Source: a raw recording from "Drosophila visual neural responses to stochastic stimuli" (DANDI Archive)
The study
The authors manipulate ion channel expression in single neuron types of the fly motion-detection circuit and image neurons in living flies viewing visual stimuli, to ask how the timing of excitatory and inhibitory inputs relates to the speed tuning of the direction-selective T4 and T5 cells. T4 receives excitation from Mi1 and Tm3, and inhibition from Mi4 and CT1.

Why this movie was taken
It is one of many recordings of Mi1 axons in control and channel-manipulated flies, and was not chosen for what it shows. This female fly overexpresses the potassium channel slowpoke in Mi1. Mi1 axons in the optic lobe carry GCaMP6f (brighter when calcium rises), imaged by two-photon at 930 nm. One greyscale fluorescence panel; scale not recorded. The clip is an excerpt (raw frames 2173-2952 of 11577), 4 raw frames averaged per frame, about 0.31 s apart, 0-59.69 s from clip start, assuming the stated 13 Hz (a series header says 3 Hz, taken as an error). Averaging hides faster changes. Stimulus content and times are not stored; horizontal stripes or uniform flicker are probably stray stimulus light. Frames appear already motion-corrected (black margins, jumps possible); 1 px smoothing, fixed contrast, no bleaching correction.

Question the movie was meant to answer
Does calcium signal in these Mi1 axons change during the visual-stimulus session, and if so where, when and how uniformly?

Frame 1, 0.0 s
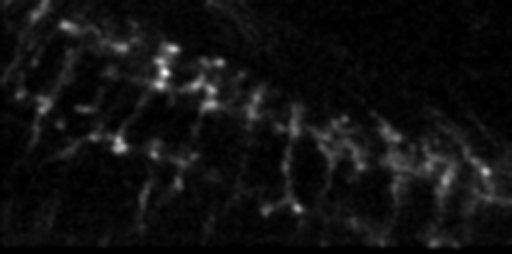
Mi1 is a columnar neuron of the fly medulla, with one cell per visual column, so the row of repeated processes here is a row of neighbouring points in the fly's visual field. From other work, Mi1 is an ON cell. Light reduces glutamate release from L1, which relieves inhibition through a glutamate-gated chloride channel; Mi1 then depolarizes with graded potentials, calcium enters its terminals, and acetylcholine excites T4 dendrites in layer M10. Slowpoke is a BK-type potassium channel opened by depolarization and calcium together. Extra slowpoke would probably repolarize Mi1 sooner and shorten its calcium signal, shifting the timing of T4's excitation relative to inhibition from Mi4 and CT1.

At the start, the Mi1 processes carry uneven GCaMP6f signal: swollen varicosities, probably synaptic sites, are brightest, while the thin neurites joining two tiers of arbor are dim. The tiers fit Mi1's habit of branching in separate medulla layers, though which layers these are cannot be told here. One stack of varicosities outshines its neighbours, which could mean higher resting calcium, more indicator, more membrane in the focal plane, or a response already under way. A single frame cannot separate these, so it serves as the reference for later change.

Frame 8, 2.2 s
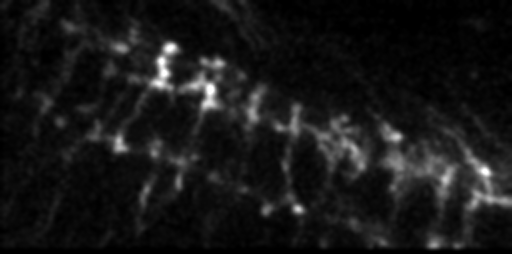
The Mi1 cells probably share a rise in calcium in the first 0.3 to 0.6 s and then largely hold it. Varicosities in both tiers brighten together across neighbouring columns, many by about half, without changing shape. They sag at 0.9 s but are bright again by 1.2 s, so the sag is a brief dip and not the end of the response. A light increment reaching many columns at once could do this, by relieving L1's inhibition of each Mi1 in parallel, and the dip could follow a momentary dimming. With no stimulus record, spontaneous activity remains possible.

The change around 1.8 s is harder to credit to calcium. The bright stack's separate varicosities merge into a thicker column, neurites at one end of the row fade, and a process at the opposite end becomes prominent, along with faint fibres outside the arbor. Such opposite, shape-changing shifts suggest that the brain moved in depth, bringing different membrane into focus. By 2.2 s the earlier view has only partly returned, so the still brighter stack is not clear evidence of a local response.

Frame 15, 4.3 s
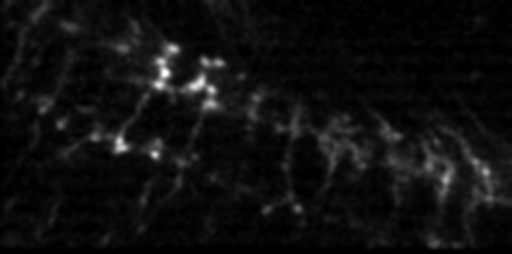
Most Mi1 columns lose much of their calcium by 4.3 s, just after one group of terminals has a local rise. A pair of varicosities in the tier farther from the bright stack brightens from 3.4 s, peaks near 4.0 s and stays raised at 4.3 s. The wedge-shaped terminal between the two bright stacks roughly doubles from 3.1 to 4.0 s, perhaps as part of the same cell, though no connecting neurite is visible. The brain keeps shifting between two slightly different depths, but the pair is brighter than before in both views, so movement alone explains its rise poorly.

The fall is broader. The paired terminals at the end of a long neurite dim from 3.7 s, and by 4.3 s they and the bushy arbors have dropped to about half or less of their 3.4 s signal, with outlines intact. Drive to these ON cells is therefore probably being withdrawn, later from the two brightest columns than from the rest. Regular striping appears in the dark background from about 3.4 s. It is probably stray stimulus light, which makes a change of stimulus a reasonable cause, though what the fly saw is unknown.

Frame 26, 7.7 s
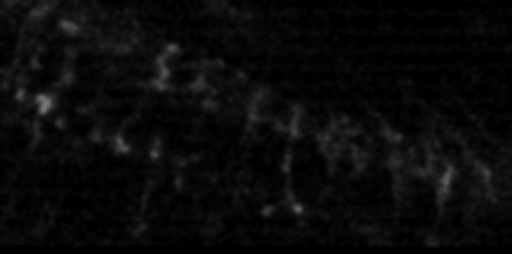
Calcium now falls to a low state along nearly the whole row, with the two dominant Mi1 columns losing it last and at different speeds. The bushy arbors and paired terminals were already dim at 4.3 s and are lower still by 5.2 s. The stack that includes the wedge-shaped terminal loses about half its signal between 4.3 and 4.9 s. Its brighter neighbour is clearly dimmer only by 6.2 s and is faint at 7.7 s, along with the swelling its thin neurite reaches in the other tier. Similar focal views at 4.3, 4.9 and 6.5 s show the decline, so depth movement, still evident at 5.5 and 7.1 s, is not the whole cause. That makes raised calcium, rather than extra indicator alone, a likelier reason for the stack's earlier brightness.

One cluster at the row's end goes the other way, brightening from about 7.4 s. That Mi1 column may be receiving different input, although movement could contribute. The bright stack's decline outlasts GCaMP6f's usual subsecond decay, suggesting waning drive. The regular background striping persists throughout, so the low state probably belongs to a steady stretch of the stimulus.

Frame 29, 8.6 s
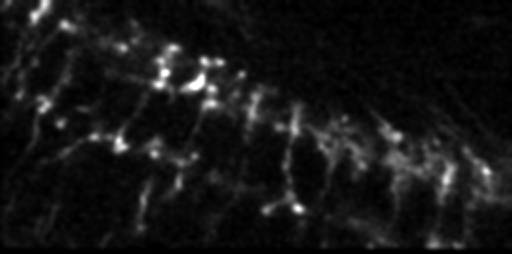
Nearly all the Mi1 columns in view now raise their calcium together, the strongest and most widespread rise so far. Varicosities in both tiers and the thin neurites between them brighten steadily from 8.0 to 8.6 s while keeping their shape and place. The dark surroundings barely brighten, so neither refocusing nor stray light explains it well. The wedge-shaped terminal and its neighbouring stack recover from faint to among the brightest, so their earlier decline was reversible and not bleaching.

The cluster that was already brightening at 7.7 s leads, bright at 8.0 s while the rest of the row is still dim, and its main varicosity is fading by 8.6 s as the others climb. Its earlier rise was therefore probably calcium. The other columns reach half their rise within about a third of a second of each other and in no spatial order, which fits shared drive with one odd column better than an edge crossing the row. The regular background striping gives way by about 8.6 s, so a change of stimulus, probably visual drive reaching many ON cells at once, is the likeliest cause. Extra slowpoke clearly does not abolish Mi1 calcium signals, but whether it shortens them cannot be judged here.

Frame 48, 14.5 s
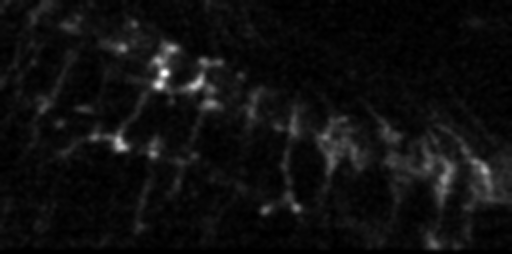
The Mi1 columns keep their calcium raised, or repeatedly renew it, for about five seconds after the shared rise, then lose much of it between 13.2 and 14.5 s. The thick, fused stacks at 10.5 and 11.7 s come from the brain moving to its second depth, so the fair comparisons are within one view. In the first view, most varicosities are at least as bright at 12.6 s as at 8.6 s and clearly dimmer by 14.5 s. In the second, the column with paired terminals and its neighbours are already dimmer at 13.5 s than at 11.7 s.

The fall is uneven. The paired-terminal column keeps little more than a third of its 12.6 s signal, and the wedge-shaped terminal, the stack beside it and the bushy arbors keep around half. The other bright stack and its far-tier swelling keep over three quarters. Bleaching would not spare them, so drive is probably waning later there, or decaying from a higher level.

During the plateau the faint background light flickers irregularly; regular striping returns near 13.2 to 13.8 s, just before the fall. Fluctuating light would repeatedly drive these ON cells, so a visual cause is likely. A plateau this long need not conflict with slowpoke shortening each response.

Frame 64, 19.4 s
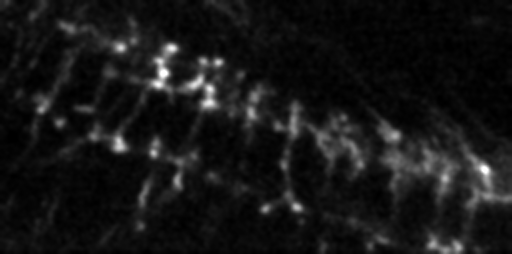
The Mi1 columns are now clearly out of step: one column at the row's end raises its calcium while the rest are low, and the rest recover as it falls. The stack that outlasted its neighbours at 14.5 s also fades by 16.9 s, with its neurite and far-tier swelling, so its input probably waned later rather than staying high. At 16.9 s the end column's varicosities in both tiers and the neurite between them become the brightest in view. They remain raised at 17.8 s and are much dimmer by 18.5 s. Movement alone would not explain this well, because neighbouring processes keep much the same shape.

Between 18.5 and 19.4 s nearly the whole row brightens within its existing outlines, again ruling out bleaching as the cause of the decline. As before the 8.6 s rise, a local rise precedes the shared one. Light changing at different points of the visual field could produce this sequence, but spontaneous activity remains possible.

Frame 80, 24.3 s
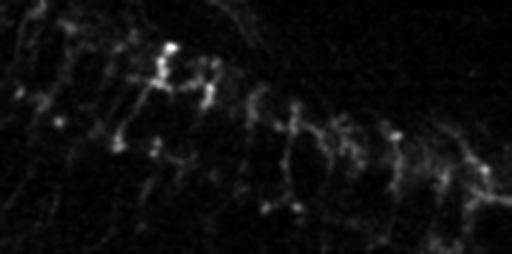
The Mi1 columns hold the calcium gained at 19.4 s as one ripple-topped plateau, then lose it together between 23.4 and 24.3 s. Varicosities in both tiers sag by roughly a fifth at 20.0 to 20.3 s, rebuild by 21.8 s, stay high at 22.8 s and slip again by 23.4 s, in views with similar outlines. None of these dips approaches the low state seen near 17 s, so they are fluctuations on sustained drive and not separate cycles. Input common to many columns would explain them more simply than a small moving feature. The faint background light flickers irregularly meanwhile, so fluctuating stimulus light is the likeliest source, though shared spontaneous activity is possible.

By 24.3 s the brain has shifted depth, so the one stack that now stands out, with its top swelling and neurite, is not clear evidence of a local response. The paired-terminal column, in view throughout, has lost about half its 23.4 s signal and the bushy arbors more than a third, so the fall is real. Regular striping has returned to the background from about 23.1 s, as it did before the falls near 4 and 14 s. The quick drop reveals nothing specific about slowpoke.

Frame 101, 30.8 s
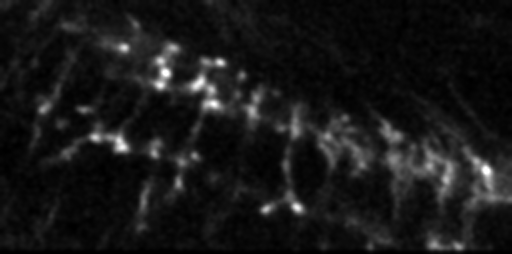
Most Mi1 columns fall to a low calcium state and stay there for about three seconds, but one column at the row's end fires alone meanwhile. By 24.6 s varicosities in both tiers are dim along the row and remain so to 28.0 s. At 26.8 to 27.4 s the end column's varicosities brighten in both tiers, peak at 27.1 s and fade, as that column did before the shared rises at 8.6 and 19.4 s. Its neighbours do not follow, so it probably receives different input.

The row then switches on in two steps. Most varicosities brighten strongly by 28.6 s, sag together by 29.5 s, and climb higher by 30.8 s. The outlines at 25.2 and 29.5 s are similar, yet the later varicosities are brighter, so movement cannot account for the rise. The sag is deepest in the wedge-shaped terminal and paired terminals but includes the beaded stack, so it is mostly a common dip.

Regular background striping spans the low state and ends near 28.3 s, when irregular flicker begins. The background light also peaks at 28.6 and 30.8 s, as calcium does, which favours visual drive of these ON cells.

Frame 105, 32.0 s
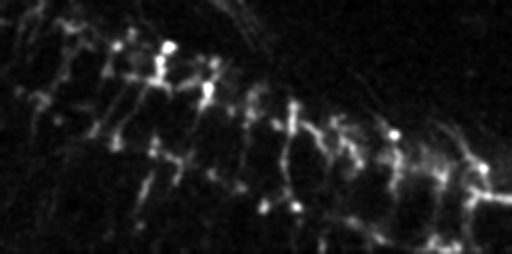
The Mi1 columns probably pass through a brief shared fall in calcium and then start to recover, before brain movement obscures the comparison. Signal slips slightly by 31.1 s. At 31.4 s it drops along the whole row, in both tiers and in the bushy arbors, while the main outlines hold. By 31.7 s the beaded stack, the neurite leading to the paired terminals and the row's end process are brighter again. A fall and return within about 0.6 s is fast but possible for GCaMP6f, and a short dimming of light would explain it simply in ON cells. Because the dip fills only one averaged frame and fibres outside the arbor already appear in it, early movement may contribute.

By 32.0 s the brain has reached its other depth: beads fuse into thick stacks, the far-tier side branch disappears and parallel neurites emerge. The very bright stacks therefore cannot be read as a local calcium surge, although the common recovery may be continuing beneath the shift. Nothing here isolates slowpoke's effect.

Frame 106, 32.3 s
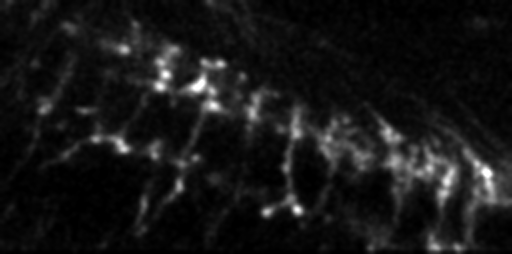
The brain has moved back to its first depth, so most of the change in these 0.3 s is different Mi1 membrane coming into focus rather than calcium. The fused stack separates into beads again, the wedge-shaped terminal and the far-tier side branch reappear, and the parallel neurites fade. Structures swap in both directions, as movement predicts. Such a quick round trip is probably the living fly's own muscle activity shifting the brain, though the frames do not show the cause.

The paired-terminal column is a better calcium gauge, because its neurite and both terminals can be found at each depth. One terminal is equally bright before and after while its partner loses about a quarter, so calcium has neither surged nor collapsed, though a small change or focus could account for the partner. With the wedge and beads also bright in the restored view, the dip at 31.4 s was probably brief. The stacks at 32.0 s were bright because calcium was raised along the row, with extra membrane in focus adding to it.

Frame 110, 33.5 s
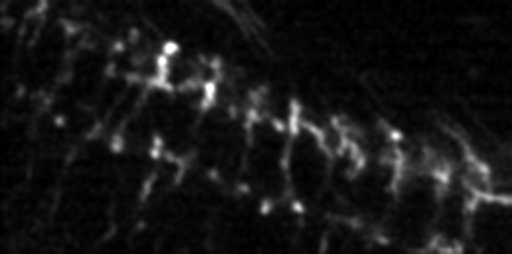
The Mi1 columns go through a small, shared dip in calcium and recover within about 0.3 s, before the brain slides to its other depth again. At 32.6 s varicosities, neurites and bushy arbors dim by about a fifth along most of the row in both tiers with their outlines intact, so refocusing explains this poorly. By 32.9 s the beaded stack, wedge-shaped terminal, paired terminals and most bushy arbors are back to their earlier level; only an arbor toward the row's far end still lags. A brief dimming of light could do this in ON cells, though the change is modest.

From 33.2 s the brain moves gradually rather than in one jump. Beads in the stack brighten and join, the wedge fades and the far-tier side branch is lost, so the very bright stacks at 33.5 s are at least partly different membrane in focus. The paired terminals persist, but the fork joining them drops out of view, so that column is a less reliable calcium gauge than I suggested.

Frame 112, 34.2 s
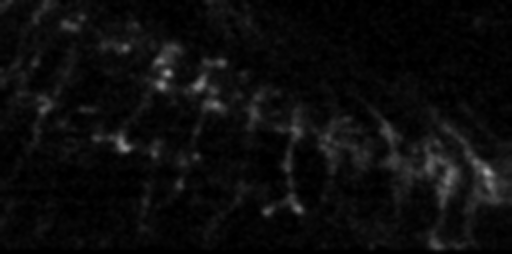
The Mi1 columns lose calcium together, ending the plateau that began at 28.6 s, and the fall starts before the brain changes depth. At 33.8 s the bushy arbors, neurites and most varicosities of both tiers dim along the row by roughly a quarter to a third while keeping the outlines they had at 33.5 s. The beaded stack falls least. Fibres outside the arbor fade too, so a little early movement may contribute.

By 34.2 s the brain has returned to its first depth: the fused stacks break into beads and the fork joining the paired terminals reappears. That swap explains the changed shapes, but probably not the low signal everywhere. The paired terminals, visible throughout, dim at each step, and even their refocused fork is weak. The arbors at the row's end keep more signal, perhaps through stronger local input or better focus.

The plateau lasted about five seconds, like those before it. Regular striping replaces the irregular background flicker at about this time, so the drive was probably withdrawn when the stimulus became steady, though spontaneous activity cannot be excluded.

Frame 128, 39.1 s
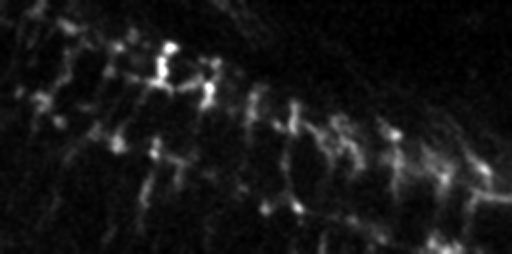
Most Mi1 columns sink further into a shared low-calcium state, then switch back on within about 0.9 s, while the end column again acts alone. Varicosities, neurites and bushy arbors weaken until the row is nearly dark at 37.5 and 38.2 s, then brighten in both tiers by 39.1 s. The brain changes depth meanwhile, but the views at 35.7 and 39.1 s match closely, so the rise is mostly calcium, and the recovery rules out bleaching.

The end column brightens at 36.0 s, with its varicosities and neurites about doubling since 35.7 s in a nearly identical view, while its neighbours stay dim. It is still bright at 36.3 s and fades by 37.2 s. A depth shift from 36.3 s complicates the later frames, but not the onset, so this is probably a local calcium rise. It follows similar solo events near 16.9 and 27.1 s, each inside a low state of the row. When the row returns, the beaded stack and its neighbour gain most and the end column gains less.

Regular background striping spans the low state and yields to irregular flicker at about 38.5 s, so renewed visual drive is the likeliest cause.

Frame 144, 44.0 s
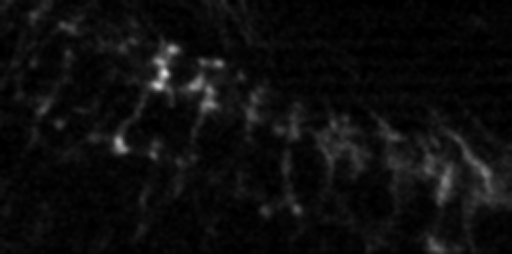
The Mi1 columns hold their renewed calcium for almost five seconds, then lose much of it together between 43.1 and 44.0 s. The rise seen at 39.1 s first continues: in the matching view at 40.6 s, the fused stacks, both paired terminals and the beaded process toward the row's far end are brighter. In the brain's other depth, most varicosities and bushy arbors stay bright from 40.0 to 43.1 s, although the paired terminals weaken by about a quarter after 40.9 s. The dimmer row at 42.5 s may be a brief shared dip, but it is seen at an intermediate depth.

By 44.0 s neurites and arbors in both tiers have faded within largely recognizable outlines, so movement alone is unlikely. The beaded stack and the far-tier swelling on its neurite keep more signal than the bushy arbors, suggesting later loss of drive or different baselines.

The background light flickers irregularly through the plateau and turns to regular striping at about 43.4 s, just before the fall. The striping does not show what the fly saw, but its timing suggests that these ON cells lost their drive when the stimulus light became steady.

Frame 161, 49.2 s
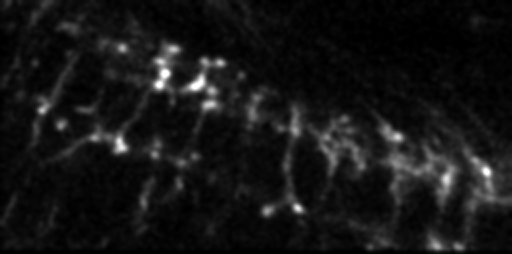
The Mi1 columns complete another shared off-on calcium cycle, the clearest so far because the outlines hold and depth movement can largely be set aside. The wedge-shaped terminal and its neighbour fade by 44.9 s, while the beaded stack and its far-tier swelling hold until then and are dim by 45.8 s. Both tiers stay low through 48.3 s, then nearly the whole row brightens by 49.2 s. Columns reach half their rise within about a third of a second of each other, so the onset is shared even though sizes differ. The end column gives no clear solo event in this low state and brightens with the others at 48.9 s.

Large shared rises have now appeared near 8.6, 19.4, 28.6, 39.1 and 49.2 s, about every ten seconds on the assumed clock. The faint background light keeps the same rhythm: regular striping through each low state, irregular flicker through each plateau. Because the two change together, a repeating visual stimulus is much likelier than an internal rhythm. Flicker alternating with steady light would fit, because ON cells respond to each brightening. Slowpoke's effect on each response stays unresolved.

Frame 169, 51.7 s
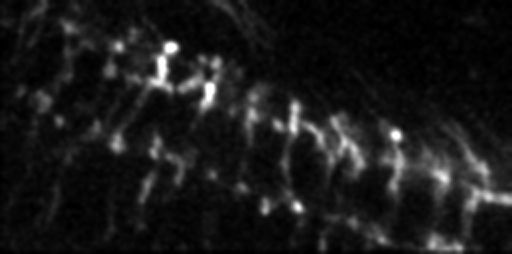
The Mi1 columns hold the calcium gained at 49.2 s with no net decline. The brain returns close to its starting depth at 50.8 s, when the far-tier side branch reappears. In that matching view the beaded stack, wedge-shaped terminal, paired terminals and bushy arbors are about as bright as at 49.2 s, and the wedge and paired terminals are brighter still at 51.1 s. A small sag near 50.2 s in the paired terminals and wedge is made good by then. Both tiers also remain lit at the intermediate depths of 50.5 and 51.4 s.

By 51.7 s the brain has reached its other depth: beads fuse into thick stacks, the wedge weakens and the side branch is lost. The surge in those stacks is therefore largely new membrane in focus. Still, they were dim at this depth at 35.7 s, so their brightness suggests that calcium remains raised.

A plateau like those after 8.6 and 39.1 s fits sustained or repeated drive to these ON cells, probably visual. It does not show how slowpoke shapes individual responses.

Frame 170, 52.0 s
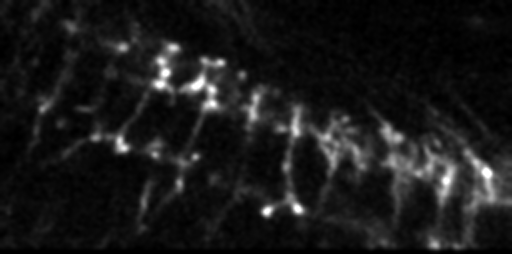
The Mi1 columns probably keep their raised calcium while the brain moves back to its first depth, so most of this 0.3 s change is different membrane coming into focus. The fused stacks separate into beads, and the wedge-shaped terminal and far-tier side branch return. At the row's far end, one round varicosity gives way to two dimmer swellings and a thick lateral process fades, while bright spots appear on the two neighbouring arbors. Such opposite changes among adjacent processes fit movement better than separate calcium responses.

The paired terminals, visible at both depths, remain bright and even gain slightly as their fork and neurite become continuous, though sharper focus could explain the gain. With the beads, wedge and bushy arbors also well lit, the plateau that began at 49.2 s has probably lasted almost three seconds. That suggests drive to these ON cells has not yet been withdrawn.

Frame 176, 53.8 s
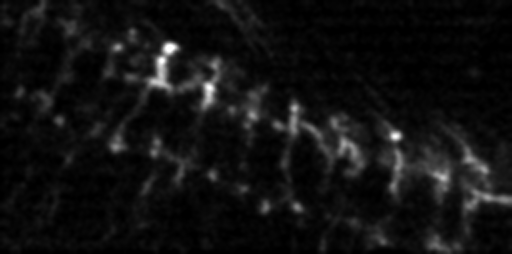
The Mi1 columns ripple on their plateau, then drop together by 53.8 s as drive to these ON cells is probably withdrawn. From 52.0 to 52.6 s the beads, wedge-shaped terminal and paired terminals dim by about a quarter with outlines intact, while the bushy arbors nearest them hold. This is a dip and not the start of the decline: by 53.2 s the wedge, both bright stacks and several arbors have regained part or all of it.

The brain then slides to its other depth. Beads fuse into a thick stack, the wedge fades, and in the end arbors a round varicosity and a single neurite sharpen as the surrounding bushy processes drop out, so those bright spots are not local surges. The paired terminals stay in view yet lose nearly half their signal between 53.5 and 53.8 s, and the bushy arbors almost a third, so the fall is probably real although their fork has left focus.

The drop comes about five seconds after the shared rise, as in the earlier cycles. Regular striping has replaced the irregular background flicker since about 53.2 s, which again ties the fall to a change in stimulus light.

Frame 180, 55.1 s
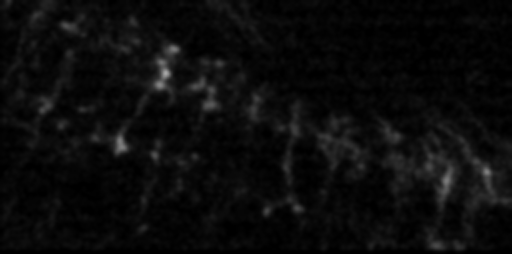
The Mi1 columns are sliding into another shared low-calcium state, so drive to these ON cells has probably been largely withdrawn. The brain returns to its first depth by 54.2 s, so the sudden loss of the fused stacks in that step is partly different membrane in focus. From then on the outlines hold, and after little net change at 54.5 s the beads, wedge-shaped terminal, paired terminals and bushy arbors all dim through 54.8 to 55.1 s, in both tiers. That fall in one view is better explained by calcium than by movement.

The beaded stack and its far-tier swelling again keep the most signal, as they did at 14.5 and 44.0 s. This column may lose its drive later, but a higher baseline or more indicator could also explain it.

The decline follows the 49.2 s rise by about five seconds, much like the previous cycle, which supports a repeating drive, probably visual.

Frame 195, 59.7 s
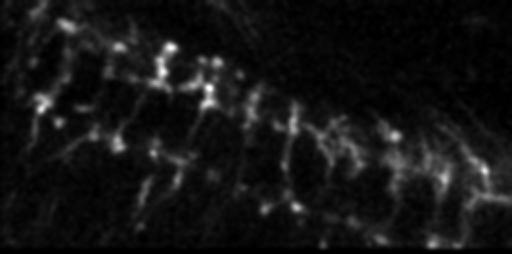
The Mi1 columns finish sinking to low calcium, then begin to switch on together as the clip ends. From 56.6 to 58.2 s varicosities, neurites and bushy arbors fade along most of the row. By 58.8 to 59.1 s both tiers have partly brightened, and the paired terminals and wedge-shaped terminal jump again by 59.7 s. Some extra brightness in the beaded stack at 59.7 s comes from changed depth, but the matching views at 57.2 and 59.1 s show that most of the first step is calcium.

The column at the row's end, beyond the beaded stack, leads. Its varicosities brighten at 56.9 to 57.5 s while the others are low, sag by 58.2 s, then peak at 59.1 s. Similar solo rises came near 8.0, 16.9, 27.1 and 36.0 s, each before a shared rise, which makes a local response credible. That column probably has different input from its neighbours, perhaps from a different point in the visual field.

This sixth shared rise keeps the ten-second rhythm and again follows the end of regular background striping, near 58.5 s. A repeating visual drive is therefore likely. Mi1 calcium changes mostly in common, with one column out of step; slowpoke's effect requires matched control flies.

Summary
Mi1 cells form a row of columns, each reporting light at one point of the visual field. From other work, light depolarizes Mi1, partly by relieving glutamate-gated chloride inhibition driven by L1 (PMC6845231), and its acetylcholine excites T4. Here GCaMP6f shows that calcium in both arbor tiers, and in the neurites joining them, rises and falls largely in common. After a raised stretch from 0.3 to 4 s, shared rises appear near 8.6, 19.4, 28.6, 39.1, 49.2 and 59.1 s, every ten seconds. Each completed plateau lasts about five seconds, with ripples, and sits roughly two to three times above the low states between them. Plateaus do not shrink across the minute, so bleaching is minor. The faint background light keeps the same rhythm: irregular flicker during plateaus, regular striping during low states. A repeating visual stimulus is therefore the likeliest cause, perhaps flicker alternating with steady light. One column at the row's end instead brightens during most low states. Brain movement in depth repeatedly changes which membrane is in focus, making many bright stacks unreliable as evidence of local calcium. Slowpoke's effect cannot be read from this fly alone.

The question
Largely answered. Mi1 calcium clearly changes, in both tiers and most columns. The best evidence comes from views with similar outlines: brightening from 8.0 to 8.6 s, 25.2 against 29.5 s, 35.7 against 39.1 s, and the low row at 45.8-48.3 s against 49.2 s. At several rises most columns reach half their change within about a third of a second of each other; the rises near 19 and 29 s are more gradual or stepped. Exceptions are the end column, which brightens alone near 16.9, 27.1, 36.0 and 57.2 s and ahead of the rest at 8.0 s, and the beaded stack, which often loses signal last (6.2, 14.5, 44.0, 55.1 s). Regular striping begins up to about a second before each fall and ends close to each rise. The striping-flicker alternation and ten-second calcium cycles also appear in two other slowpoke flies. Stimulus content is still unknown, depth shifts hide some intervals, and averaging hides fast events. One control recording with the same background rhythm changed by only a few percent, but differences in view, display and fly prevent any conclusion about slowpoke.

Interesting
1. Mi1 calcium is high when the background light fluctuates and low when it is steady, although average background light differs only modestly. Ripples on the plateaus also tend to follow the light, though scattered fluorescence may contribute. An ON cell that responds more to brightening than to dimming would raise its average calcium during flicker. I am fairly sure of the association, less of the mechanism. Recording the stimulus alongside L1 and Mi1, with steps and flicker of equal mean, would decide.

2. The end column brightens in most low states, though not clearly at 45-48 s, and shows little extra during plateaus. It may view a different part of the scene, be suppressed by wide-field flicker, or belong to a different cell type. I am fairly sure of the events at 16.9, 27.1 and 36.0 s, which begin in steady views. Mapping each column's receptive field with small flashes, then full-field flicker, would separate these.

3. The beaded column often keeps signal longest, although it fades with the others by 16.9 and 45.8 s. It could have a higher calcium baseline, later loss of input, more indicator, or different slowpoke levels. Confidence is moderate. A calcium-insensitive red marker would correct for focus and membrane, and voltage imaging with a measure of slowpoke expression could compare excitability.

